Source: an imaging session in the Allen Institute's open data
# VIP cells in visual cortex favour the picture the mouse overlooks

A mouse watched eight photographs flash by and licked for water whenever one gave way to another. It caught most changes, unless the new picture was one particular scene, which it nearly always let pass. That same scene was the favourite of the VIP interneurons in a patch of its primary visual cortex. While it was repeating, their signal was more than twice as high as for the other seven, and the gap was much wider when the animal was aroused.

The session held a second surprise. Halfway through, the mouse stopped working, and later its pupil narrowed for long stretches. VIP cells are known as cells of arousal, yet some of them became more active in this state and took on a sharply timed response that had been barely present before. These observations come from twelve cells in one mouse on one day.

## The circuit and the experiment

VIP cells are inhibitory neurons named after the peptide they make, vasoactive intestinal peptide. Other work has shown that they inhibit somatostatin interneurons, which in turn inhibit pyramidal cells, so VIP activity can loosen a brake on the cortex. Somatostatin cells also inhibit VIP cells, making the two types rivals. Acetylcholine from the basal forebrain excites VIP cells through nicotinic receptors (Alitto and Dan, 2013, Frontiers in Systems Neuroscience). In visual cortex they respond best to low contrast and tend to be suppressed by high contrast, the reverse of somatostatin cells (Millman and colleagues, 2020, eLife).

Here the cells carried the calcium indicator GCaMP6f and lay 175 micrometres deep, in layer 2/3 of an adult male mouse that was head-fixed on a running disc. For an hour, a picture appeared for a quarter of a second every three quarters of a second, with grey in between. Each picture repeated in a series, typically for about ten seconds, before changing. There were 35 series of each picture, and 178 flashes were omitted without warning. Five minutes of grey screen came before and after the task, and a short film shown ten times ended the session. The mouse had been trained on other pictures and was meeting this set for the fifth time.

For 31 minutes the mouse worked, reporting 75 of 108 changes, although it often licked too early and also licked at 6 of 15 sham changes. Then it quit and reported none of the remaining 166. It ran for much of the next seven minutes and sat mostly still for the last 22.

Activity is given as a cell's rise in fluorescence, as a percentage of its resting brightness. That brightness is mostly background, so the percentages understate the cells' true changes. A nearly silent cell reads about 1%. Differences are given in percentage points.

## 1. The cells burst together during arousal, and the task barely recruits them

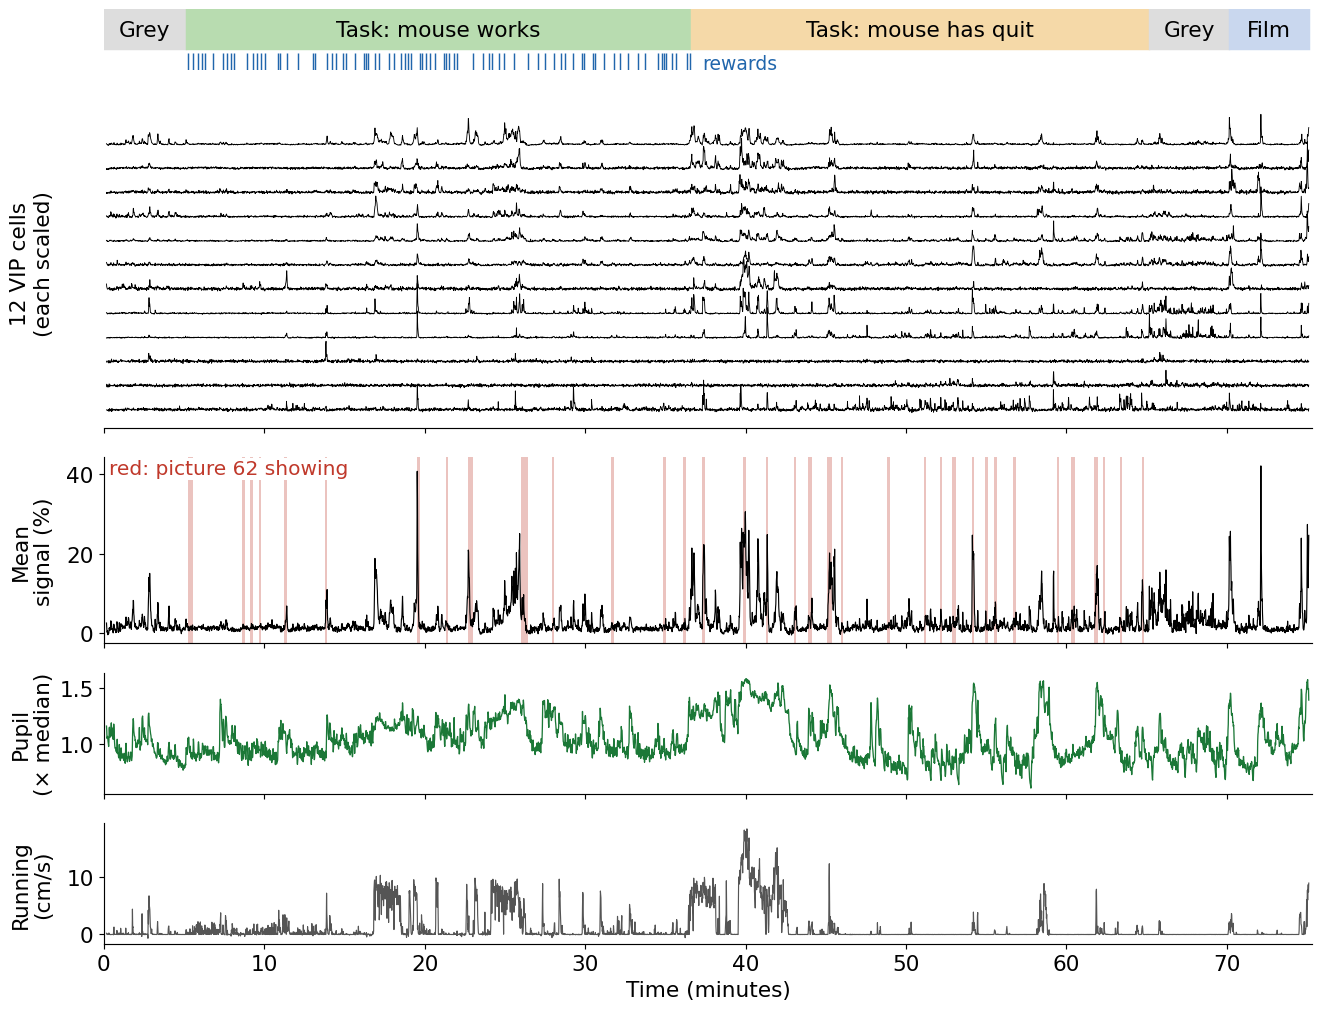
Most of the time these cells were quiet. The population's median signal during the task was 1.5%, broken by bursts that lasted seconds and reached about 40%. The average pair of cells correlated at 0.32, against zero when their records were shifted in time, and one common fluctuation accounted for 42% of the variation. Neighbours were no more alike than distant cells.

Eight of the twelve cells followed both pupil size (correlations of 0.30 to 0.54) and running speed (0.24 to 0.57). A wide pupil, meaning more than 15% above its median diameter, filled 29% of the task but held 95% of the most active twentieth of its seconds. The population averaged 3.1% with a wide pupil alone and 6.6% when the mouse also ran. Yet it stayed below 2% in about three of every ten wide-pupil seconds, so arousal did not guarantee a burst. Movement of the brain under the microscope did not explain the bursts (correlation 0.03).

Doing the task was a different matter from being aroused. In the first ten minutes the mouse reported 20 of 33 changes while its VIP cells idled at 1.4%. In the seven minutes after it quit they averaged 5.7%, but it was then running with a wide pupil. Running at similar speed and pupil size gave 5.3% during work and 5.2% afterwards. Even the 80 rewards did not lift the population (a change of −0.2 points), although they widened the pupil and one cell did rise. Reward recruits VIP cells across the cortex in mice first learning an auditory task (Szadai and colleagues, 2022, eLife). Perhaps a well-predicted drop of water no longer does so.

A shared input such as acetylcholine is the probable source of the bursts, though it was not measured. Pairs still correlated at 0.22 after allowing for pupil, running and picture, so the cells also share something that these outward signs miss.

## 2. One picture lifts the population, and the mouse fails to report it

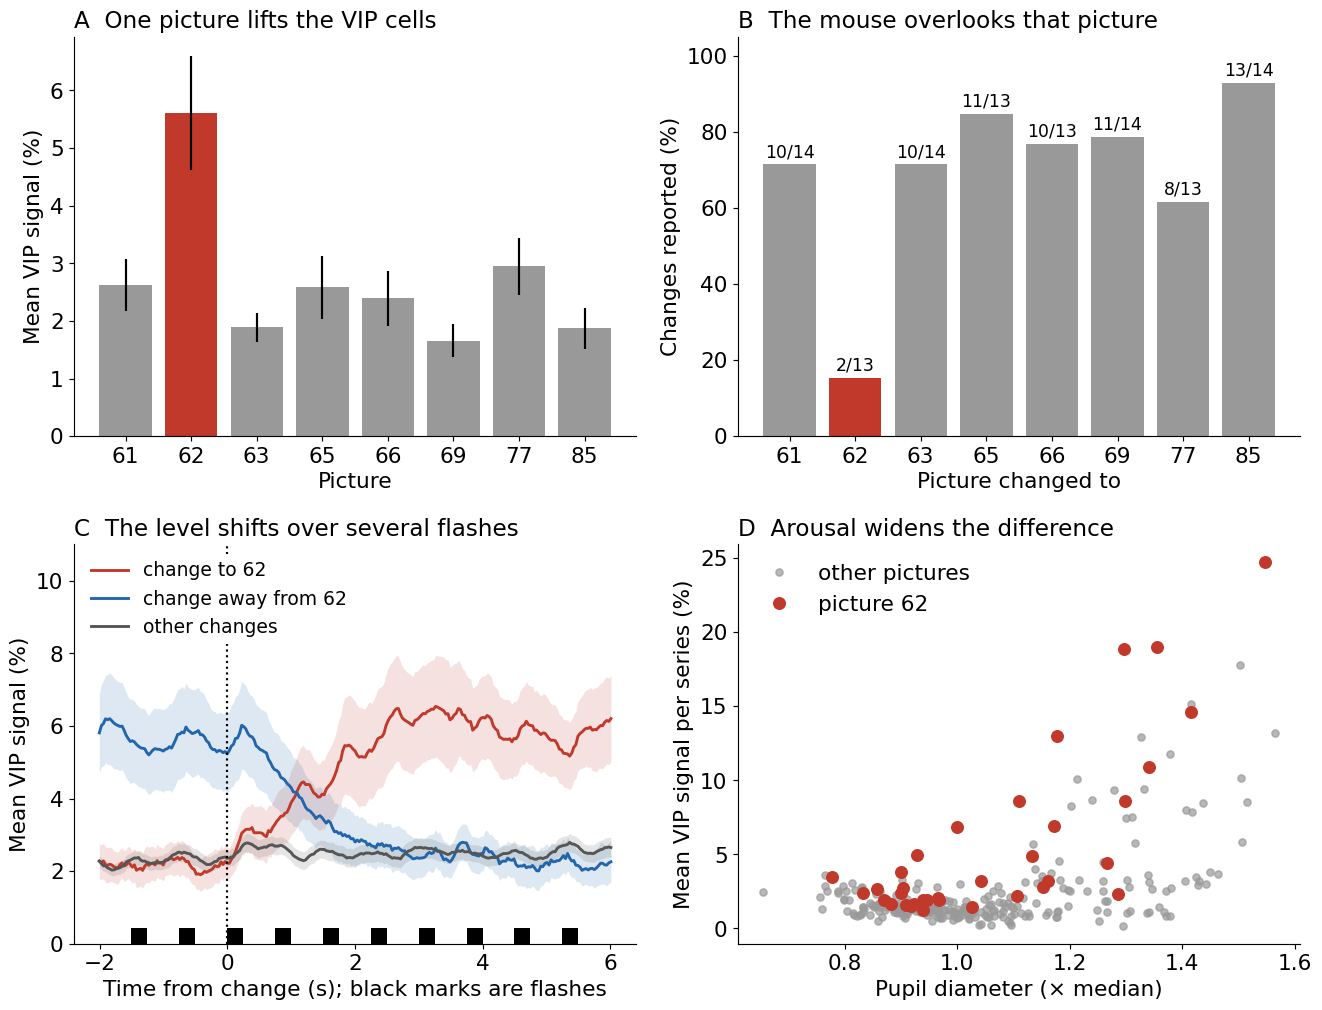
The favoured scene is number 62 in the stimulus catalogue. From its third flash onward the population averaged 5.6%, against 2.3% for the other pictures (panel A). None of 5,000 shuffles of the picture labels produced so large a lead for any picture. A few large bursts inflate the mean, but the effect was consistent: 34 of its 35 series exceeded the median of the other pictures' series. Six cells clearly distinguished among the pictures, and all six preferred this one.

While it was still working, the mouse reported only 2 of 13 changes to picture 62, against 73 of 95 changes to the others (panel B; p = 0.0002 after allowing for eight pictures). Each result is firm, but their link rests on one picture: the cells' favourite would be the most missed by chance one time in eight.

Missed rewards cannot explain the extra activity, because the preference was clearest after the mouse had quit and no picture brought water (6.9% against 2.4%). During work it was 3.7% against 2.2%, with two other pictures close behind. Average pupil size and running did not differ among pictures. The pupil did creep up by about 6% during picture 62, against 1% otherwise, but the preference survived in series with a still mouse and a small pupil (2.3% against 1.5%).

The preference was a sustained level that spanned flashes and grey gaps alike (panel C). After a change to picture 62, the signal gained 0.8 points on the first flash, 1.8 on the second and 3.9 on the fourth, and then held. It fell at a similar pace when the picture changed again. That symmetry means slow clearance of calcium could account for much of the climb, so the climb need not reflect strengthening synapses.

The simplest explanation is a guess, because the photographs were not available for inspection. Picture 62 may offer little contrast in the part of the visual field that this cortex serves. It would then recruit few somatostatin cells and leave VIP cells free to fire, as weak gratings do. If the picture is faint more widely, the mouse would also find its arrival hard to notice. On this view, the VIP activity and the misses have a common cause. Nothing here shows that VIP cells cause misses, and the mouse caught 12 of 13 changes away from picture 62. Indeed, artificially exciting these cells improves contrast detection in mice (Cone and colleagues, 2019, eNeuro).

## 3. The picture's effect is larger during arousal

Picture and state did more than add (panel D above). With the pupil below the wide range, picture 62 raised the signal from 1.5% to 2.9%. With a wide pupil it raised it from 4.4% to 10.8%, a gain more than four times as large. Picture 62 filled 11% of the task but held 36% of its most active seconds.

In stretches of the session held out for testing, picture identity alone predicted up to 8% of the variation from one series to the next. Pupil and running predicted 43%, and adding the two sources gave 55%. Letting arousal scale the effect of the picture raised this to 65%.

Two cautions apply. Only twelve series of picture 62 came with a wide pupil. When arousal was judged just before each series began, the amplification pointed the same way but was no longer statistically secure.

A threshold would produce this pattern. Arousal may push VIP cells towards firing while most pictures hold them back through inhibition. When a permissive picture meets an aroused animal, VIP cells could gain the upper hand over their somatostatin rivals and free themselves further. The indicator, which responds disproportionately to rapid firing, may exaggerate the effect.

## 4. The cells respond as if the new pictures were familiar

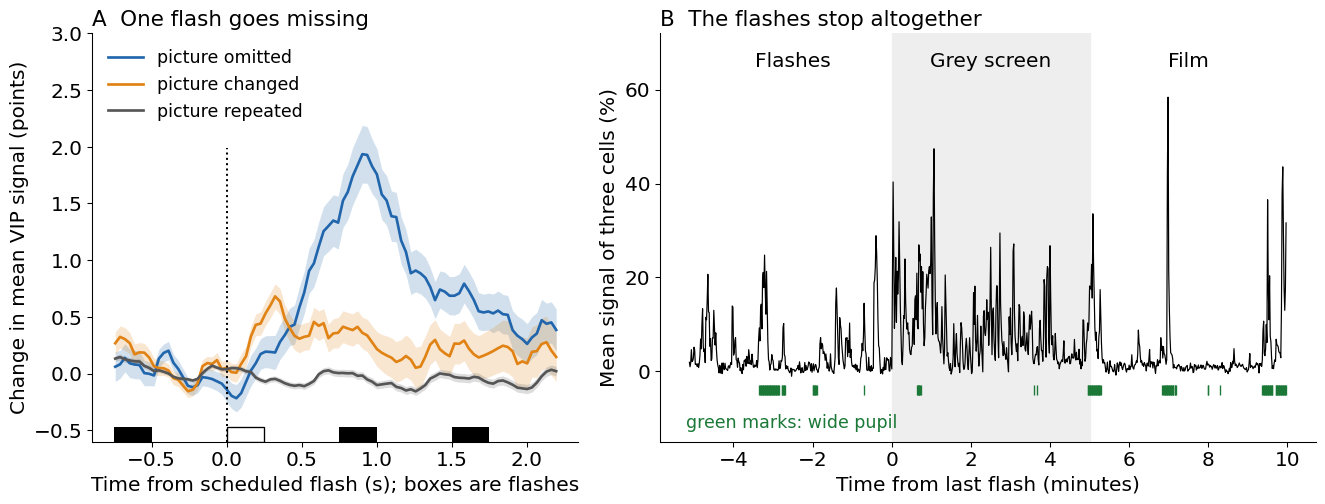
In this task, novel pictures are known to drive VIP cells directly. Familiar ones suppress them, and the cells then ramp up when a flash is left out (Garrett and colleagues, 2020, eLife). The cells here showed the familiar pattern, although the mouse had met these pictures in only four earlier sessions (panel A). An average repeated flash evoked no rise. A change of picture added 0.5 points, about equally whether or not the mouse reported it. An omission added 1.6 points and reliably raised nine of the twelve cells. The ramp began about 0.2 seconds after the flash was due and peaked at 0.9 seconds, just after the next picture arrived.

The ramp did not depend on the mouse caring about the task. It measured 1.4 points during work and 1.5 in the last 22 minutes. It did depend on arousal, doubling from 1.1 to 2.2 points with a larger pupil, and omissions themselves changed neither pupil nor running. It was also unreliable: only 29% of omissions produced a rise beyond the range that covers 95% of ordinary flashes.

This fits a gradual escape from the suppression left by the last picture, much as electrical recordings in the same task have been interpreted (Nitzan and Buzsáki, 2025, Science Advances). The ramp's size ranged from 0.3 to 3.6 points depending on the preceding picture, as that account would predict, but the evidence for this difference was borderline. The session cannot exclude a contribution from expectation.

## 5. When the flashes end, some cells stay active for minutes

The end of the task acted like an omission that never finished. Two seconds after the last picture vanished, the population reached 14%, with the mouse motionless and its pupil narrow. Counting only such calm moments, the signal averaged 1.2% in the last minute of flashes and 6.1% in the first minute of grey. It was still 3.0% in the final two minutes of grey. No five-minute stretch of calm during the task had exceeded 2.2%. During the film, it dropped to 1.2% in calm moments.

Three cells carried most of this release (panel B above), and all three were among those that preferred picture 62. Across the twelve cells, the size of the release tracked the size of that preference (rank correlation 0.71), although brighter cells would tend to score high on both. The favoured picture may therefore spare the cells from suppression, as a blank screen does. It may also excite them, since its first flash added 1.0 points within half a second, when an omission had added only 0.3.

Nor was a blank screen sufficient. The same grey before the task gave only 1.5% at the same pupil size. An hour of flashes may have left the cells' inhibitory inputs adapted, or the animal's state may have changed in a way the pupil does not show. Drift in focus is an unlikely cause, since activity switched on within seconds and subsided again with the film. This transition happened only once.

## 6. Some VIP cells come alive when the pupil narrows

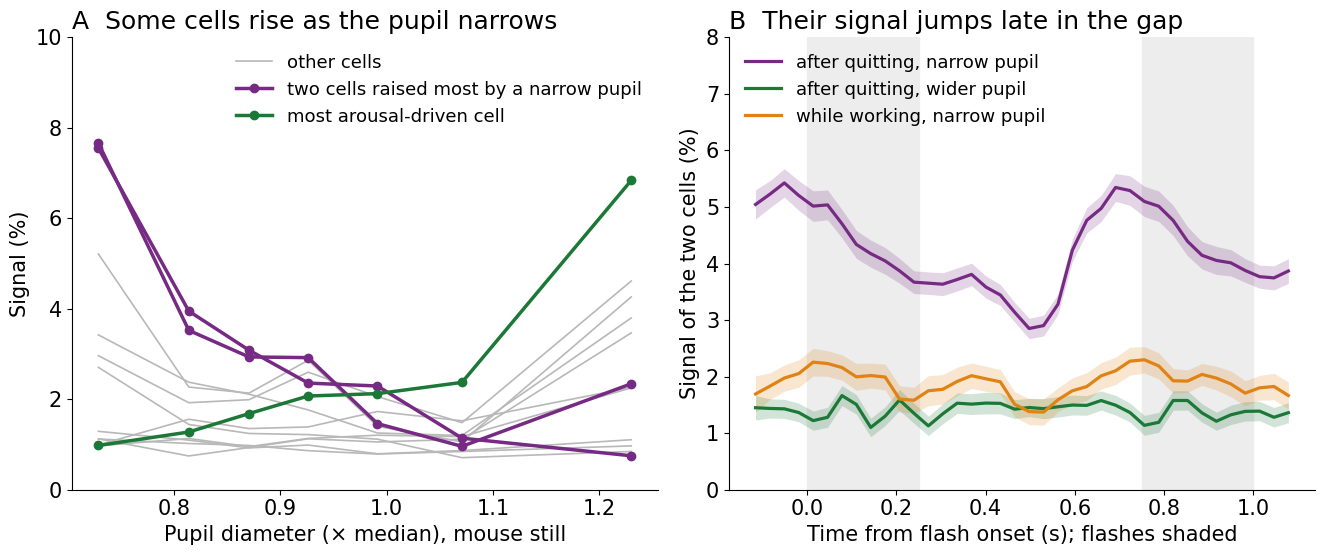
In the last 22 minutes of the task, with the mouse sitting still, five cells were more active the narrower the pupil became (rank correlations of −0.21 to −0.44). Two others kept a clear positive relation. The two strongest of the five averaged 4.8% when the pupil was at least 15% below its median, against 1.3% when it was slightly above (panel A). The relation held in each third of this period, so slow drift does not explain it. Several cells were active at both extremes of pupil size, and even these two gave their largest bursts of the task with a wide pupil.

The two cells also showed precise timing (panel B). With the pupil at least 10% below its median, their signal jumped by 1.9 points, starting about 0.3 seconds after a picture disappeared and peaking just before the next. The jump was 0.1 points with a wider pupil in the same period. It was about 0.4 points at narrow-pupil moments during work, although the pupil was then less constricted and both cells were dimmer. The average reflects occasional large events, with jumps above 10 points in about 7% of narrow-pupil gaps, and the two cells tended to jump in the same gaps (correlation 0.41). Two more cells showed a weaker version.

Activity that rises just before a scheduled picture could be taken for anticipation. Here it was strongest when the mouse had lost interest, which makes a rebound from inhibition more plausible. One guess is that a drowsy thalamus and cortex answer each flash with a pause followed by a synchronous volley, and that certain VIP cells receive this volley strongly. Drowsiness is inferred from the pupil and the stillness alone. Whatever the source, VIP activity was not a simple gauge of arousal, and cells of the same genetic class reported the same change of state with opposite signs.

## 7. A few cells reveal the animal's state, while the picture comes through faintly

Whether the mouse was running in a given second could be read from a typical single cell with 64% accuracy, where chance is 50%. Four cells gave 78% and all twelve 83%, tested on held-out stretches of the session. The best single cell already gave 80%. The cells largely repeat one message about state, as their shared bursts would suggest.

Picture identity accumulated more slowly. Using only activity in the grey gaps of a series, one cell identified which of the eight pictures was repeating 18% of the time, four cells 23% and twelve cells 31%. Chance is 12.5%, and shuffled labels never exceeded 20%. A single gap gave 21%. Picture 62 was the easiest, at 54%, but the other seven could still be told apart without it (32%, against a chance level of 14%). Pupil, gaze and running together did no better than chance. The cells therefore carry a weak trace of the scene while the screen is blank, perhaps inherited from nearby pyramidal cells and prolonged by slow calcium signals. The film, by contrast, evoked almost nothing repeatable (median correlation between showings 0.04).

Only the gaps were used because a little light from the screen reached the detector, shifting the background by up to 0.8% in step with each picture. This leak cannot explain the preference for picture 62, which persisted through the gaps and whose leak was unremarkable.

## What this suggests about the circuit

In this mouse, arousal and running were the strongest influences on VIP cells, and working for water added little. During the task, the cells were most active when an aroused animal faced the picture it found hardest to report. Together with the known wiring, this suggests a circuit that loosens inhibition when an alert animal receives weak visual evidence, and that has a second mode, carried by a few cells, when alertness fades. Large bursts did not require that picture or a blank screen, however. With a wide pupil the cells averaged 10% during the film, which held a burst as large as any in the task.

The later links in that account are untested here, since neither somatostatin nor pyramidal cells were recorded. The twelve cells are also those active enough to be seen, and their resting brightness drifted in both directions over the session, which makes distant periods harder to compare than neighbouring ones. The account does make a clear prediction: lowering the contrast of any of the other seven pictures should make it behave like picture 62, for both the cells and the mouse.

